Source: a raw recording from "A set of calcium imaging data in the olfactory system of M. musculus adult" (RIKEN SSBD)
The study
The authors use in vivo two-photon calcium imaging at several levels of the adult mouse olfactory system, comparing activity during nasal airflow and during odors at several dilutions.

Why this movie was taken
It is one trial of a concentration series (octylamine, 'Pna' and blank trials), made to compare odors and dilutions. The label 'Pna2700' is read as probably phenethylamine, 1:2700. The mouse is living and tracheotomized, with artificial sniffing, one cycle per 0.6 s (inferred). The indicator is GCaMP3 (brighter when calcium rises), in mitral/tufted cells, inferred to be their dendrites in glomeruli. Both panels show the same 509 x 24 µm strip. Top: gray fluorescence, lightly smoothed. Bottom: dF/F against the mean of 37-42 s: black no change, red +30%, yellow +80%, white +150% or more, blue -25%, cyan -50%. 377 frames, 0.106 s apart, each the mean of 3 scans, cover 37.0 to 76.9 s of a 77 s recording. Stimulus times are unknown. There is no motion or bleaching correction, and detector offset is not subtracted, so shifts or focus changes can also alter dF/F. The trial was not chosen for what it shows.

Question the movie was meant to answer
Does fluorescence change along the strip during this odor trial, and if so where, when and in which direction?

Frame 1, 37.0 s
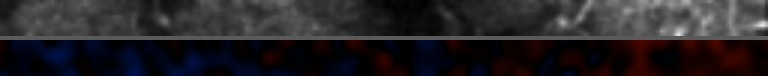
Mitral and tufted cells are the olfactory bulb's output neurons. Each typically sends an apical dendrite into one glomerulus, where it branches into a tuft and meets the axons of sensory neurons carrying one receptor type. Odor in the inhaled air drives those axons, which release glutamate onto the tuft; calcium enters with depolarization and spiking, and GCaMP3 brightens. Periglomerular, short-axon and granule cells inhibit the same neurons, so an odor can also lower their calcium. With artificial sniffing through the tracheotomized mouse's nose, airflow alone may rhythmically stimulate sensory neurons. This trial asks what an odor, probably dilute phenethylamine, adds.

The strip crosses several patches of mottled neuropil, probably glomerular tufts, separated by a dark gap that may be a vessel or a space between glomeruli. Thin bright processes, probably dendrites, border the brightest patch, at one end.

The tissue now appears near rest. The brightest patch sits slightly above its 37–42 s mean and the broad neuropil at the opposite end slightly below, both weakly and patchily. Because this frame belongs to the reference window, the contrast is no evidence of an odor response; sniff-locked or spontaneous activity, noise, or a small tissue shift could each produce it.

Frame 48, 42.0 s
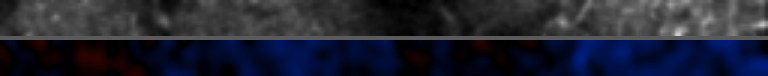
The mitral and tufted tufts show no sustained response during this reference period; their calcium instead rises and falls with every artificial sniff. The far-end patch swings by about 3% around its mean, the brightest patch by about 5–6% and the neuropil beside the gap by about 6%, each once per 0.6 s. The dim neuropil beyond the gap hardly takes part (under 1%). A no-odor trial from the same preparation shows the same rhythm in the same regions, so airflow rather than odor probably drives it; respiration-locked bulb activity is thought to arise largely from airflow-sensitive sensory neurons (PMC8007577).

The regions peak in a fixed order: the far-end patch first, the two halves of the gap-side neuropil about 0.1 s later, and the brightest patch roughly 0.14 s after that. Timing is nearly uniform inside a region and steps at its borders. That fits glomeruli, where tufts share sensory axons of one receptor type and mitral dendrites are coupled by gap junctions (PMC3459005). Staggered sensory input or local inhibition could set the order. The bright processes hold their positions, arguing against lateral tissue shift as the source, though small focus changes remain possible.

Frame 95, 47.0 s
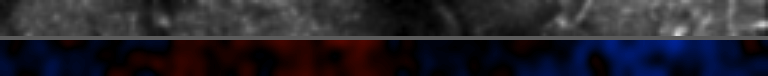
The mitral and tufted tufts still show no odor response; airflow keeps driving them once per 0.6 s, with the same order of regions as before. The gap-side neuropil alternates above and below its mean by about 6%, the brightest patch by 5–6% and the far-end patch by about 3%. The rise of the gap-side neuropil at 47.0 s is one more of these peaks.

The far-end patch again leads, so at 44.4 s it is already up while its neighbor is still low. Sensory volleys may reach these glomeruli at slightly different times within each sniff, or local inhibition may delay some of them; the calcium signal alone cannot tell.

Beneath the swings, the average level of the brightest patch sinks to about 5% below its reference mean, and that of the gap-side tufts by 2–4%. A no-odor trial shows a decline of similar size over these seconds, so this is more likely bleaching or slow adaptation to airflow than inhibition specific to this trial.

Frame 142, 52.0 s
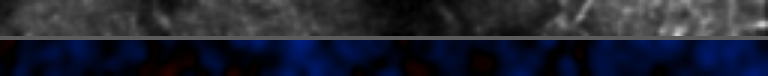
The mitral and tufted tufts still show no odor response, only the regular airflow rhythm. The gap-side neuropil keeps its 0.6 s swings, low near 47.8, 50.3 and 52.0 s, and was just past one of its peaks at 49.5 s. The brightest patch follows with its usual delay: low at 48.7 s, slightly above its mean beside the bordering dendrites at 49.5 s, and about 10–15% below at 51.1 s, one of its ordinary troughs.

At 51.1 s the gap-side neuropil and the far-end patch are slightly up while the brightest patch is low, so this dip is not a field-wide brightness loss; it is the lag between glomeruli.

The average of the brightest patch continues to sink, to about 5–8% below its reference, which makes peaks above the mean rarer and troughs deeper. The same patch declines by a similar amount in a no-odor trial, so bleaching or slow adaptation of its airflow-driven input fits better than intermittent inhibition.

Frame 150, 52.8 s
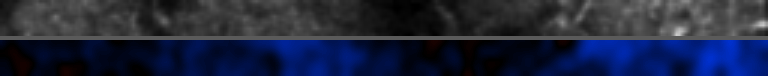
The mitral and tufted tufts continue to follow the airflow rhythm, seen here through one full cycle. Neuropil beside the gap is about 11% low at 52.1 s, back at its reference mean at 52.4 s, and low again at 52.7 s. The brightest patch follows about 0.1–0.15 s later: it is 13–15% low at 52.3 s, recovers to about 5% low at 52.5 s and dips again by 52.8 s. Both intervals match the 0.6 s sniff that has paced these regions since the start. Staggered sensory input or inhibition could set the lag.

The dim neuropil between these regions stays near rest, so field-wide brightness loss is unlikely. The mouse's own breathing, separated from nasal airflow by the tracheotomy, could still shift focus, but it would have to move neighboring glomeruli at different times.

The brightest patch recovers only to slightly below its mean because its average has sunk by about 8–11%, somewhat more than in a no-odor trial at this time. Bleaching or slow adaptation probably accounts for most of this. No odor-evoked rise is evident.

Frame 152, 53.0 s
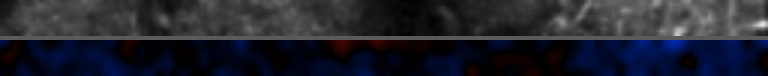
The mitral and tufted tufts complete another small recovery in the same order as before. Neuropil beside the gap, low at 52.8 s, is back near its reference mean one frame later. The brightest patch stays low then and fades toward rest only at 53.0 s, still slightly below its mean. Recoveries in the two regions were last seen at about 52.4 and 52.5 s, so both recur after roughly one inferred sniff, with the lag preserved at about 0.1 s.

This repeat strengthens the idea of airflow-driven input reaching these glomeruli at slightly different times, although delayed release from local inhibition could give the same order. The stagger is hard to explain by one rigid focus shift, but breathing could deform the tissue unevenly.

The far-end patch barely changes, and the faint patches just above the mean beside and beyond the gap are within the usual flicker. No odor-evoked rise is evident.

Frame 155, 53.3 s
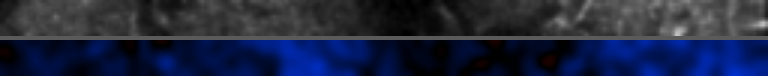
The mitral and tufted tufts enter another falling phase, and the neuropil beside the gap leads again. It slips from near its reference mean at 53.0 s through two intermediate steps to about 12% below at 53.3 s. The brightest patch is closest to rest at 53.1 s, starts down at 53.2 s on the side away from the bordering dendrites, and is broadly 10–14% low by 53.3 s.

The gap-side neuropil has now been low at 52.1, 52.7 and 53.3 s, one 0.6 s sniff apart each time, as expected for airflow-driven input. The reference averages many sniffs, so these dips need not mean active inhibition; calcium clearing from the tufts between sensory volleys could also produce them.

The dim neuropil between the two regions stays near rest, arguing against whole-field dimming, although uneven breathing-driven focus shifts remain possible. The lag in this fall is about one frame. No odor-evoked rise is evident.

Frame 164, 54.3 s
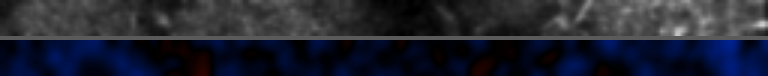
The mitral and tufted tufts run through two more sniff-length cycles, again with the neuropil beside the gap leading. That neuropil recovers to about its reference mean by 53.6 s, is about 11% low near 53.9 s, and is up again at 54.2 s. The brightest patch is still low at 53.6 s and 54.2 s and recovers only at 53.7–53.8 s and 54.3 s. Both regions therefore repeat at about 0.6 s with a lag of 0.1–0.2 s, which strengthens the case for airflow-driven input arriving at different times.

Averaged over many sniffs, both regions rise in about 0.25 s and fall over about 0.35 s. This mild asymmetry suits calcium entering with a sensory volley and then clearing; swings of only about 12% from trough to peak are also modest enough for slow GCaMP3 to follow. Uneven breathing-driven focus shifts could still contribute.

The brightest patch again peaks no higher than about rest, as expected from its slowly sinking average. No odor-evoked rise is evident.

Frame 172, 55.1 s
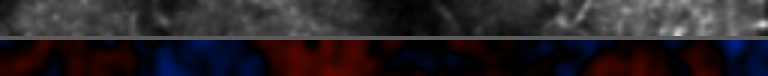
The mitral and tufted tufts complete one more sniff-length cycle, then several regions rise together in a way the rhythm does not predict. Neuropil beside the gap is low at 54.6 s and near its mean at 54.8 s. The brightest patch again lags, staying low through 54.7 s and nearing rest by 55.0 s.

The gap-side neuropil begins its usual fall at 55.0 s, but at 55.1 s, when its next low is nearly due, its half nearest the gap jumps to about 8% above its mean. The brightest patch, which should now be falling, edges above its mean instead, and the far-end patch rises too, while the other half of the gap-side neuropil stays low. That split suggests it may contain more than one glomerulus.

The off-phase rise is probably the start of odor-driven input to selected glomeruli. In a no-odor trial the gap-side tufts and brightest patch go on with their ordinary falls at this time, which makes a routine change in airflow a poor explanation. A single frame is still thin evidence, although the bright processes show no sideways movement.

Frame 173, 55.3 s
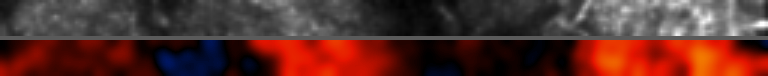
Mitral and tufted cells in at least two regions are now strongly excited, probably by the first odor-bearing sniff to reach their glomeruli. The brightest patch climbs from about rest at 55.1 s to roughly 35%, and 50% in its strongest spots, while the gap-side half of the neighboring neuropil reaches about 30%. Both far exceed the earlier swings of about 12% from trough to peak, so the rise at 55.1 s was an onset rather than flicker. Sensory axons are probably releasing enough glutamate to depolarize the tufts and drive calcium entry through voltage-gated and glutamate-receptor channels.

The response is selective: the far-end patch rises only about 10%, the dim neuropil stays near rest, and the other half of the gap-side neuropil remains slightly low, supporting separate glomeruli there. The brightest patch keeps its texture as it brightens, making a shift or focus change an unlikely main cause. It has two stronger spots, perhaps unevenly active tufts or two glomeruli. Neither responding region rises at this time in a no-odor trial from the same preparation, so the odor, rather than an unusually strong airflow, is the likely cause, although the valve time is not recorded.

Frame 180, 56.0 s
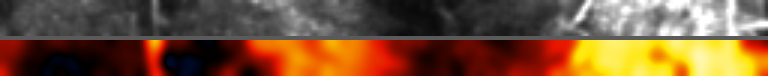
Odor-bearing sniffs are probably now adding together in the mitral and tufted tufts. The brightest patch climbs to about 80–90% by 55.5 s, slips back at 55.7 s, then rises again to roughly 100% at 56.0 s. The gap-side neuropil follows the same course, easing at 55.7 s and reaching about 50%. The second rise starts near 55.8 s, about one sniff after the 55.1 s onset. Calcium and slow GCaMP3 have not cleared before the next volley, so the response builds in steps, making a single irregular airflow unlikely. The earlier lag between these regions is now no more than about one frame.

A thin process beside the far-end patch also brightens from about 55.4 s, by about 35% overall and 65% at its brightest, probably a dendrite of an excited cell. Neuropil beside the dendrites bordering the brightest patch climbs to about 30%, and the dim neuropil beyond the gap to about 12%, both with little trace of the dip; this may be slower local recruitment or out-of-focus signal.

The far-end patch's weak rise fades. The neuropil next to the thin process keeps the slightly low level it had before the odor, so it shows absent drive rather than odor-evoked inhibition.

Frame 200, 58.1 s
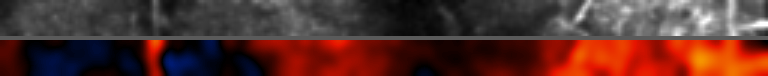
Mitral and tufted cells in the excited glomeruli stop building calcium after the second sniff and settle into a weaker response that still rises with every sniff. Successive peaks of the brightest patch fall from about 100% at 56.0 s to 85%, 75% and 70% by 57.8 s, and its troughs from about 60% at 56.3 s to under 40% at 58.1 s. The gap-side tufts adapt less: their peaks slip only from about 50% to 45%, their troughs from 28% to 19%.

The loss is largest after the first sniffs and then slows, which suggests sensory adaptation or growing local inhibition more than fading odor, since fading odor should weaken both glomeruli alike. In other mice, glutamate input to such tufts often adapts over repeated odor inhalations (PMC8059884). The two regions still peak almost together.

The thin process keeps swinging with the sniff and eases from about 40% to 25–35%, consistent with continued excitation of its cell. The neuropil beside it is no lower than before the odor, so inhibition there is not supported. The far-end patch only swings around rest, so selectivity persists.

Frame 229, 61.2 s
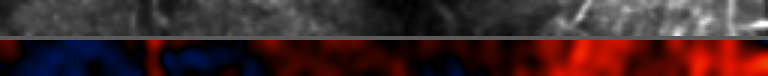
Mitral and tufted cells in the excited glomeruli hold a steady, sniff-by-sniff odor response for nearly three more seconds, then start to lose it. Each sniff from 58.4 to 60.8 s lifts the brightest patch to about the same average peak, 56–64%, and the gap-side tufts to 33–40%. Peaks no longer decline much, so the early adaptation has nearly run its course. Troughs deepen slowly, to about 28% in the brightest patch, as calcium clears further between volleys.

The fall then breaks this pattern. After the 60.8 s peak the brightest patch drops to about 20% by 61.2 s, below its previous troughs, and the gap-side tufts to about 6%, also below theirs of about 16%. The thin process falls from about 24% to 11%. Sensory drive may be ending, allowing calcium to clear, although an unusually deep trough remains possible.

The neuropil beside that process and the far-end patch hold near the levels they had before the odor, so neither reports inhibition. The neuropil around the bordering dendrites falls only a little, and may be slower to clear.

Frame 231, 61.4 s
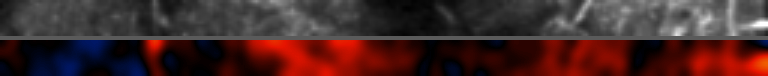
Mitral and tufted cells in the gap-side glomerulus receive another sensory volley before their earlier calcium has cleared. Their neuropil climbs in two steps from about 6% at 61.2 s to about 21% at 61.4 s. The brightest patch does not join: it keeps fading, to roughly 10–18%. The opposite directions make a uniform brightness or focus change unlikely.

The rise of about 15 percentage points is close to the pre-odor, airflow-linked swings of about 12 and smaller than most of those during the odor, but it rides on a raised calcium level. Airflow alone might therefore produce it, or a little odor may remain. The gap-side drop by 61.2 s was thus at least partly a trough. During the odor the two regions rose almost together, so the missing rise in the brightest patch suggests that its drive is failing first, although it may simply lag as it did before the odor.

The neighboring half of this neuropil stays near its mean. The far-end patch is slightly low, but no lower than in a no-odor trial, so it gives no sign of odor-driven inhibition.

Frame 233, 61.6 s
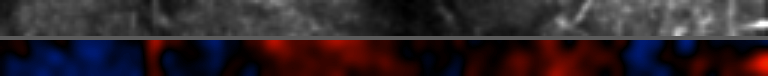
Mitral and tufted cells of the brightest patch have now lost their odor response: their tufts fall from about 10–18% to the reference mean by 61.6 s, and slightly below it in parts of the side toward the bordering dendrites. Sensory drive has probably ended there, letting calcium clear. The small undershoot matches this patch's lowered level before the odor, so it need not mean new inhibition.

The gap-side tufts peak at 61.4 s and slip to about 9%. Whether it kept the near-zero lag of the odor period or the earlier lag of 0.1–0.2 s, the brightest patch should have begun recovering by now; it has not, so my suggestion that it might simply lag looks weaker, although ongoing decay could hide a small rise.

Neuropil around the bordering dendrites still holds about 11%, outlasting the patch, as does the bright process at the strip's end (about 15%). That favors slower local activity or clearance over out-of-focus light from the patch. The thin process also stays about 9% up, and the neuropil beside it is near its mean.

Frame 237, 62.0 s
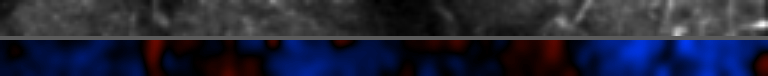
Mitral and tufted cells in both odor-excited glomeruli now drop below their reference level. The brightest patch sinks without a pause, from its mean at 61.6 s to about 12–15% below by 62.0 s, and the gap-side tufts fall from about 9% above to 8% below.

With 0.6 s sniffs, the gap-side tufts, last highest at 61.4 s, should be recovering by 62.0 s, but they are still falling. The brightest patch has fallen for more than one sniff without a visible rebound. The neighboring half of the gap-side neuropil makes a faint rise of about 4% that is due at this sniff, so the airflow probably continued and the failure belongs to the glomeruli that had responded. Post-odor inhibition by local interneurons or weakened sensory drive now looks plausible. The depth still resembles the pre-odor dips.

Neuropil around the bordering dendrites (about 4%) and the thin process (about 7%) stay slightly raised, while a bright process at the strip's end beside the brightest patch decays more slowly, only now reaching its mean. Uniform dimming is therefore unlikely.

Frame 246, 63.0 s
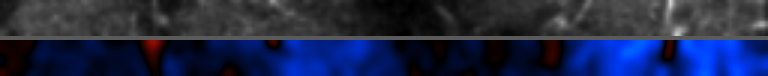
Mitral and tufted cells in both odor-excited glomeruli now remain below their reference level and hardly rebound with each sniff. The brightest patch sinks to 21–24% below its mean, and the gap-side tufts settle around 11–15% below. After the gap-side peak at 61.4 s, recoveries were due near 62.0 and 62.6 s; the first is missing and the second is only about 3 percentage points.

No general pause in airflow explains this, because the neighboring half of the gap-side neuropil keeps swinging by a few percent at the 0.6 s rhythm. The loss is therefore confined to the glomeruli that had just responded. Interneurons recruited during the odor may hold the cells down, or their receptor-specific axons may have adapted. In other mice, suppressed calcium in these cells nearly always came with reduced glutamate input (PMC8059884), which makes weakened axonal drive at least as likely.

The bright process at the strip's end falls to about 15% below its mean, and the raised neuropil around the bordering dendrites returns to rest, consistent with slower clearance there. The thin process stays about 5% up, and a dendrite crossing the brightest patch is close to its mean, so uniform dimming is unlikely.

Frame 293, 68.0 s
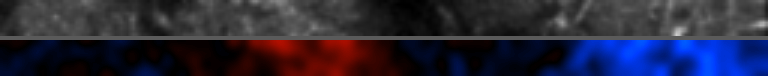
Mitral and tufted cells in the two odor-excited glomeruli now part ways: the gap-side tufts recover their sniff-by-sniff drive, while those of the brightest patch stay suppressed. The gap-side peaks return at once and climb with successive sniffs, from 7% below the reference mean at 63.2 s to about the mean at 63.8 s, 4% above by 65.6 s, 9% above at 66.2–67.4 s and 12% above at 68.0 s. Troughs between them rise too. Such a gradual recovery over about five seconds suits synaptic or receptor adaptation, or inhibition, wearing off.

The brightest patch remains about 20–25% below its mean throughout, and its swings shrink to about 1%, roughly a fifth of those before the odor. In a no-odor trial the same patch swings normally over these seconds, only about 5–12% low on average, so this suppression follows the odor and is not bleaching. Lasting local inhibition or adaptation of its receptor-specific axons fits better.

The thin process returns to rest by about 64 s. The dendrite crossing the brightest patch keeps falling, to nearly 20% low at 67 s, and then turns up slightly, so it does not simply clear leftover calcium.

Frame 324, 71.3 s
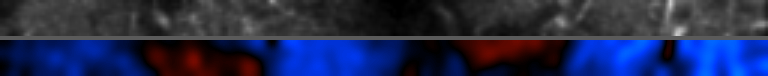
Mitral and tufted cells across the strip now lose the sniff rhythm, probably because the artificial nasal airflow stops. The gap-side tufts keep peaking about 10–12% above their mean every 0.6 s until 69.8 s. They then fall without the next rebound, to 14% below by 70.3 s and about 20% below from 71.0 s, deeper than their pre-odor troughs. The far-end patch and the other half of the gap-side neuropil also stop swinging, and the far-end patch sinks to about 10% below its mean.

A no-odor trial and other odor trials show the same loss at the same time, so this is neither an after-effect of the odor nor chance focus drift. These tufts were apparently held up by airflow-driven input, and their calcium now clears to a lower resting level. The brightest patch barely changes, from 18–22% to 22–27% low, so after the odor it had already lost nearly all its airflow-driven signal.

From about 70.6 s the neighboring half rises to 4–8% above its mean and the dim neuropil to about 6%. Loss of lateral inhibition from the silenced glomeruli could release these cells. The border between the opposing halves strengthens the separate-glomeruli reading.

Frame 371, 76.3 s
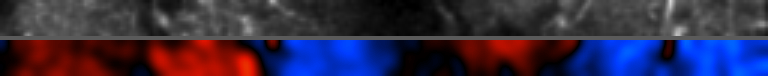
Mitral and tufted cells now hold a second activity pattern, almost the reverse of the odor response, with no sniff rhythm left in any region. The neuropil between the gap-side tufts and the thin process climbs from about 4% to 16% by 72.1 s and 24% at 73.4 s, then fluctuates irregularly between about 12% and 25%, highest again near 75.4 s. The dim neuropil beyond the gap rises to about 12% and stays there. The far-end patch recovers from about 10% below its mean at 72.5 s to zero by 73.6 s and about 10% above at 76.3 s, also in irregular waves.

The gap-side tufts stay 20–21% low and the brightest patch 21–26% low, both varying by only about 1%. Tufts that lost airflow-driven input are thus quiet, while the rising regions show their own slow activity, perhaps spontaneous firing released from lateral inhibition.

A no-odor trial develops the same pattern at the same time, with a weaker rise in the neighboring half. The pattern therefore probably follows the end of airflow rather than the odor, and neither rebound nor focus drift is needed to explain it. Landmarks hold position to within a fraction of a micrometer.

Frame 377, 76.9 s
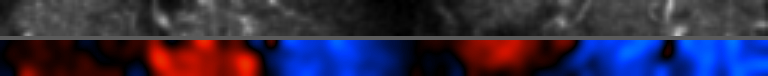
Mitral and tufted tufts of the far-end patch make one more irregular swing while the second activity pattern holds elsewhere. Their signal fades from about 10% above its mean at 76.3 s to rest by 76.7 s, then edges up to 4% by 76.9 s. A similar dip from 6% to about rest began at 74.3 s and was not repeated every 0.6 s, so this is probably slow spontaneous activity and not an airflow-driven cycle.

The gap-side tufts stay 20–21% low and the brightest patch 21–26% low for a whole sniff length, without their earlier swings. Missing airflow-driven input explains that most simply, because the same silence falls at the same time in a no-odor trial. The neuropil beside the thin process stays 16–21% up, so its activity looks sustained.

Overall, the odor response is the selective rise in the brightest patch and gap-side tufts from about 55.1 to 61.5 s, absent from the no-odor trial, followed by a brief loss in the gap-side tufts and a lasting one in the brightest patch. The switch near 70 s is separate from it and common to trials with and without odor.

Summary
Mitral and tufted cells receive sensory-axon glutamate on dendritic tufts in glomeruli, while local interneurons inhibit them; GCaMP3 brightens as their calcium rises. From 37 s the tufts rose and fell every 0.60 s by 3–6% around their mean, probably driven by airflow: the far-end patch first, the gap-side tufts about 0.1 s later, the brightest patch about 0.14 s after that. At 55.1 s the brightest patch and gap-side tufts rose off-phase, then climbed in two sniff-spaced steps to about 100% and 50% by 56.0 s, as if successive odor-bearing sniffs summed. A thin process, probably a dendrite, joined them; the neighboring neuropil did not. Every later sniff gave another peak, adapting until about 58 s and then steady to 60.8 s. By 62.0 s both regions lay below reference. Airflow-driven swings returned gradually in the gap-side tufts (63–70 s), but the brightest patch stayed 20–25% low with almost none. At about 70 s the rhythm stopped everywhere: the gap-side tufts fell to 20% low, while the neighboring half and dim neuropil rose about 12–25%.

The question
Yes for where, when and in which direction. The brightest patch and gap-side tufts rise from 55.1 s, peak at 56.0 s, keep sniff-locked peaks to 60.8–61.4 s and return to reference at 61.6–61.8 s. The thin process rises too (about 35–40%), and neuropil by the bordering dendrites about 30%; the far-end patch rises only briefly by about 10%, and the neuropil beside the process stays near rest. This rise is absent from a no-odor trial, where the brightest patch instead drops to about 15% low during the same seconds, and it recurs in phenethylamine-labeled trials at 1:900 and 1:8100 with nearly the same size. It is therefore very probably odor-evoked, and nearly saturated or insensitive over these dilutions. The later loss in the brightest patch (62–70 s) also follows the odor, since the no-odor trial keeps swinging. The changes from 70 s occur at the same time in the no-odor trial, so they are not an odor effect; the end of nasal airflow is the likeliest cause. Valve and airflow times are inferred, odor names and dilutions come from file labels, and each condition was checked in one trial. Lateral drift is negligible; a slow decline of a few percent before the odor also appears without odor.

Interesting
1. The brightest patch lags the gap-side tufts by about 0.14 s with airflow alone but only about 0.04 s during the odor, mainly because the brightest patch moves earlier. Odor may override the timing that airflow gives each glomerulus. The shift is measured over many cycles here (fairly sure); its cause is not known. Recorded sniff pressure and faster imaging of sensory axons and tufts together would test it.

2. After the odor, the brightest patch loses its airflow swings and sits almost at the level it later has when the rhythm stops. It seems to be disconnected from airflow drive for at least 8 s, while the gap-side tufts recover over about 5 s. Adaptation of its receptor-specific axons or presynaptic inhibition would fit (moderately sure of the effect, unsure of the cause). Glutamate or axon-calcium imaging, with and without GABA-receptor block, could separate these.

3. When the rhythm stops, driven glomeruli fall silent while neighboring neuropil becomes active with slow, irregular fluctuations. Airflow might normally hold these neighbors down through lateral inhibition (a guess). Logged airflow, switching it off at varied times and blocking inhibition would test it.

